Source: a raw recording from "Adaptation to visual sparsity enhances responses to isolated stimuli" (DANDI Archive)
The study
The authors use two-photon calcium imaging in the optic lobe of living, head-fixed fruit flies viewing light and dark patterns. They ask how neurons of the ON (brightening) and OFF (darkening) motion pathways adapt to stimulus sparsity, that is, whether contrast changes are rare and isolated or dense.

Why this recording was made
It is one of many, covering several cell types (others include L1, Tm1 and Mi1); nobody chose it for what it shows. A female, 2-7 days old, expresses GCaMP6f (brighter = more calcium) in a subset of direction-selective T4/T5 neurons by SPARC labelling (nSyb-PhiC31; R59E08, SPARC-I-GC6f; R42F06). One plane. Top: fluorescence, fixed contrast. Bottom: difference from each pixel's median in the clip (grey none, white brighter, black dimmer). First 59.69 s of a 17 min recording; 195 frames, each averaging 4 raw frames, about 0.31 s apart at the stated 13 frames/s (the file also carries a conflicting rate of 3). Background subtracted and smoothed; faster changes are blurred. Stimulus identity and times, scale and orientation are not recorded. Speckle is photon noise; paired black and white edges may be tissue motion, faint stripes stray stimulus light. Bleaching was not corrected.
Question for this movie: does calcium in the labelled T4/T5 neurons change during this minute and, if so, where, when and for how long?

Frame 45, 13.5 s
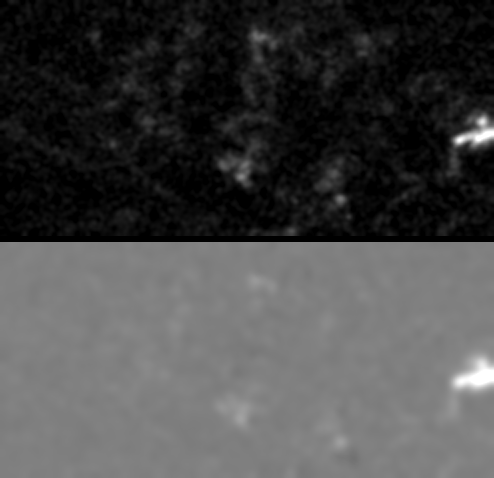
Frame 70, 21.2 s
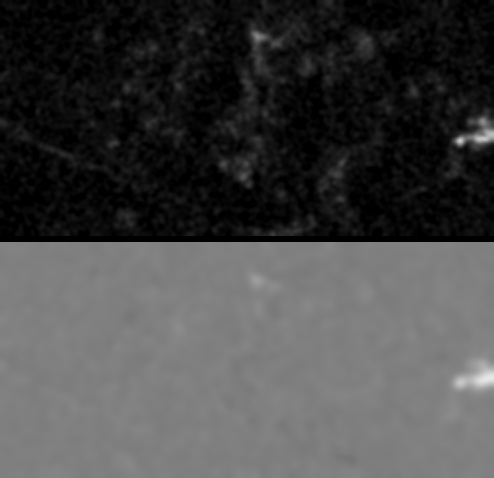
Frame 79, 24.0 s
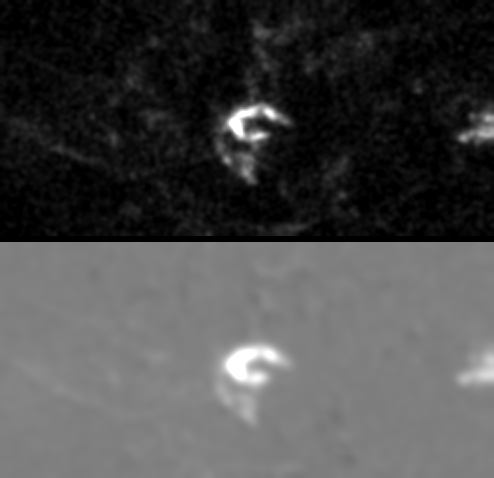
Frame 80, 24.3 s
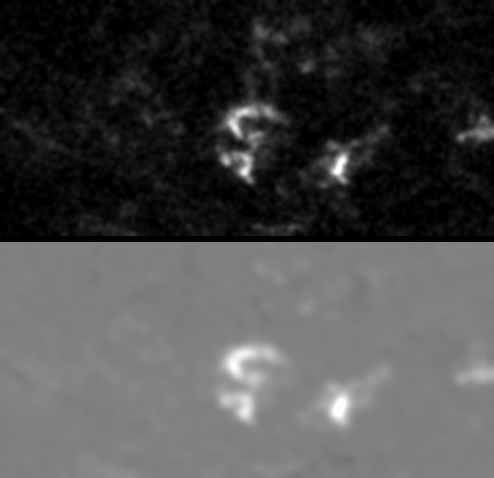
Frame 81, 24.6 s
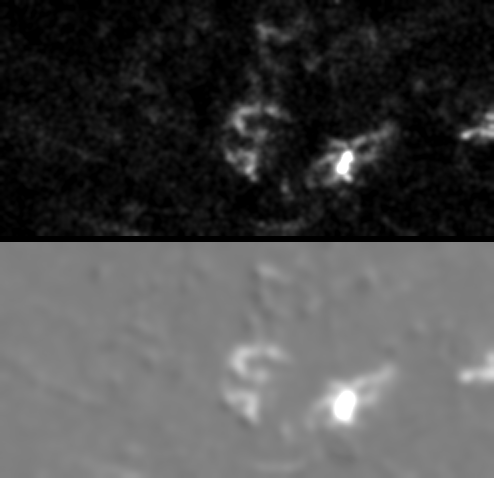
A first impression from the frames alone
Two sites hold opposite, many-second calcium plateaus that follow probable local brightness and darkness. Seen: the edge neurite is raised from 13.5 to about 25.5 s and from 32.6 to about 45 s. The outer varicosity is raised from 25.2 to 32.3 s and from 45.8 to 57.5 s, and also fluctuates upward in the first seconds. They exchange states as each wave passes. Photon noise in unlabelled tissue suggests a bright screen during the first set and a dark one during the second. Known: T4/T5 cells are usually described by responses to moving edges, while some of their inputs carry sustained luminance signals. Brief events in this same movie clear in about a second, so indicator decay alone does not explain the plateaus. Inference: calcium entry is sustained or repeated under tonic ON or OFF drive. Labelling outside T4/T5 is another possibility.

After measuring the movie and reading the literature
Two opposite, seconds-long calcium states following probable brightness
In one fly, one site among labelled motion-detecting neurons held raised calcium for about 12 seconds in each of two probably bright periods and another for 7 to 12 seconds in two probably dark ones, while most sites in the same view only flashed for a second or so.

The decisive tests cannot be run: these files hold no stimulus times, cell identity, second channel or later cycles. What follows is one fly, one minute.

T4 and T5 neurons are usually described by brief responses to moving edges, and most labelled sites behave so: 38 of 40 responsive peaks have a half-height width of 0.3-1.5 s. Two places do something else. A neurite cut by the right border is raised four- to six-fold from 13.2 to 25.5 s and again from 32.6 to 45.2 s, with a short dip. A varicosity across the gap is raised at 25.2-32.9 and 45.8-58.5 s, and more weakly in the first seconds. Away from the switches their high and low ranges do not overlap. Lateral drift, saturation and stray light are too small, and indicator decay too fast, to explain this; axial shift is not excluded.

The brightness reading is reasonable. Noise in dim tissue is about 19 while the edge is high and 13-14 while the outer site is high. Two other T4/T5 flies share the noise course, and Mi1, an ON cell, follows its own noise at r 0.80. Of 50 labelled peaks, 5 separate all bright from all dark epochs, against 0 or 1 under any other grouping.

Several measurements go against the reader's account. The states are not smooth: the edge swings by 27-41%, in both halves of the site together, so repeated bursts are as likely as tonic entry. Its second state declines while the screen is probably still bright. Only three of four switches are near-coincident; in the first, the outer site falls about four seconds before the edge rises. The outer site's correlation with whole-field brightness is matched by 12% of circular shifts. Event order fits a moving border in two of four sweeps. Repetition is weak: 2 of 43 peaks in one fly, ON only, and 0 of 38 in the other.

The favoured explanation is sustained or repeated ON and OFF drive through slow inputs, which are published for Tm9, Mi4, Mi9, L1 and L3. Control T4/T5 terminals hardly respond to full-field flashes, so these states would be unusual under a uniform screen, and ordinary if a border or texture lay in these receptive fields. The cause and mechanism are inferred. The source abstract reports opposite signs to light and dark in dense stimuli; its text and figures were not seen. Four-frame averaging may merge fast bursts, but cannot create states of 7-12 s. The full 17-minute recording with stimulus times would decide.

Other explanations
1. Repeated brief responses to a static border or texture that the fly's retina sweeps across while the screen is bright or dark. For: shared bursts within each state. Against: steady noise shows no slow whole-field flicker, though that does not exclude local texture or eye movement. About 22%; not separable from the favoured account here.
2. Labelled cells outside T4/T5. For: the edge site is cut by the border, the outer one cannot be traced to a cell. Against: driver lines chosen for T4/T5 (record). About 13%.
3. Slow spontaneous or state-dependent activity coinciding with the screen. For: few epochs, outer site's circular-shift result, weak repetition. Against: epoch test and repeated switching near sweeps. About 10%.
4. Focus or tissue shift, stray light, saturation, background subtraction. Against: small shifts, stable centroids, dim-tissue change of about 4 units against 120-430 at the sites, opposite signs. About 3%.
5. Slow indicator decay alone: contradicted by 0.29-0.81 s decays, one at the outer site itself. About 2%.

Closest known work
Nearest opened: PMC13211874 (passages), T4/T5 axon-terminal GCaMP6f. Control T4 and T5 hardly respond to 5 s full-field ON/OFF flashes; blocking C2 and/or C3 makes T4 respond strongly to light onset, decaying more slowly with C3 blocked; Mi1 has a sustained plateau. Same: T4/T5 calcium under light steps. Differs: controls lack the response. Left as new, if real: opposite 7-12 s states at single sites in an unmanipulated fly.
PMC8371135 (passages): Tm9, a T5 input, responds sustainedly to full-field OFF and negatively to ON; T4/T5 voltage is contrast-opponent. Same: signed, sustained drive. Differs: input cells or voltage.
PMC8967382 (passages): L3 and L1 have sustained luminance-dependent calcium over 10 s flashes. Differs: lamina neurons, higher in the dark.
PMC7069908 (passages): review; Mi4, Mi9 and Tm9 step responses are low-pass. Differs: inputs, not T4/T5.
PMC6917495 (passages): T5 voltage, fast depolarization and persistent hyperpolarization. Differs: no persistent excitation in the passages seen.
PMC5582866 and PMC10673857: searched inside for sustained/tonic words, no match. PMC7502748: a lead from memory, not in the open collection.

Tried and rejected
Lateral motion, saturation, stray-light offset and indicator decay as causes.
Tests against or inconclusive: circular shift (outer site, 12% exceed; edge 0%, but with autocorrelated shifts and two cycles this is weak); event order against x (2 of 4 sweeps); pixel relabelling in 815 and 882 (not specific); site test in 815 (0 of 38); L1 and Tm1 noise proxies (uninformative).
Raw-data handling: each frame averages four raw frames, so bursts faster than 0.3 s could be merged into an apparently sustained state; averaging cannot make 7-12 s states. Single-plane excerpting means axial shift could contribute. The one-minute excerpt limits the epochs to two or three and was not chosen for these sites, but the sites were picked by eye first. Per-frame background subtraction changes the whole field one way and cannot give opposite signs of this size.

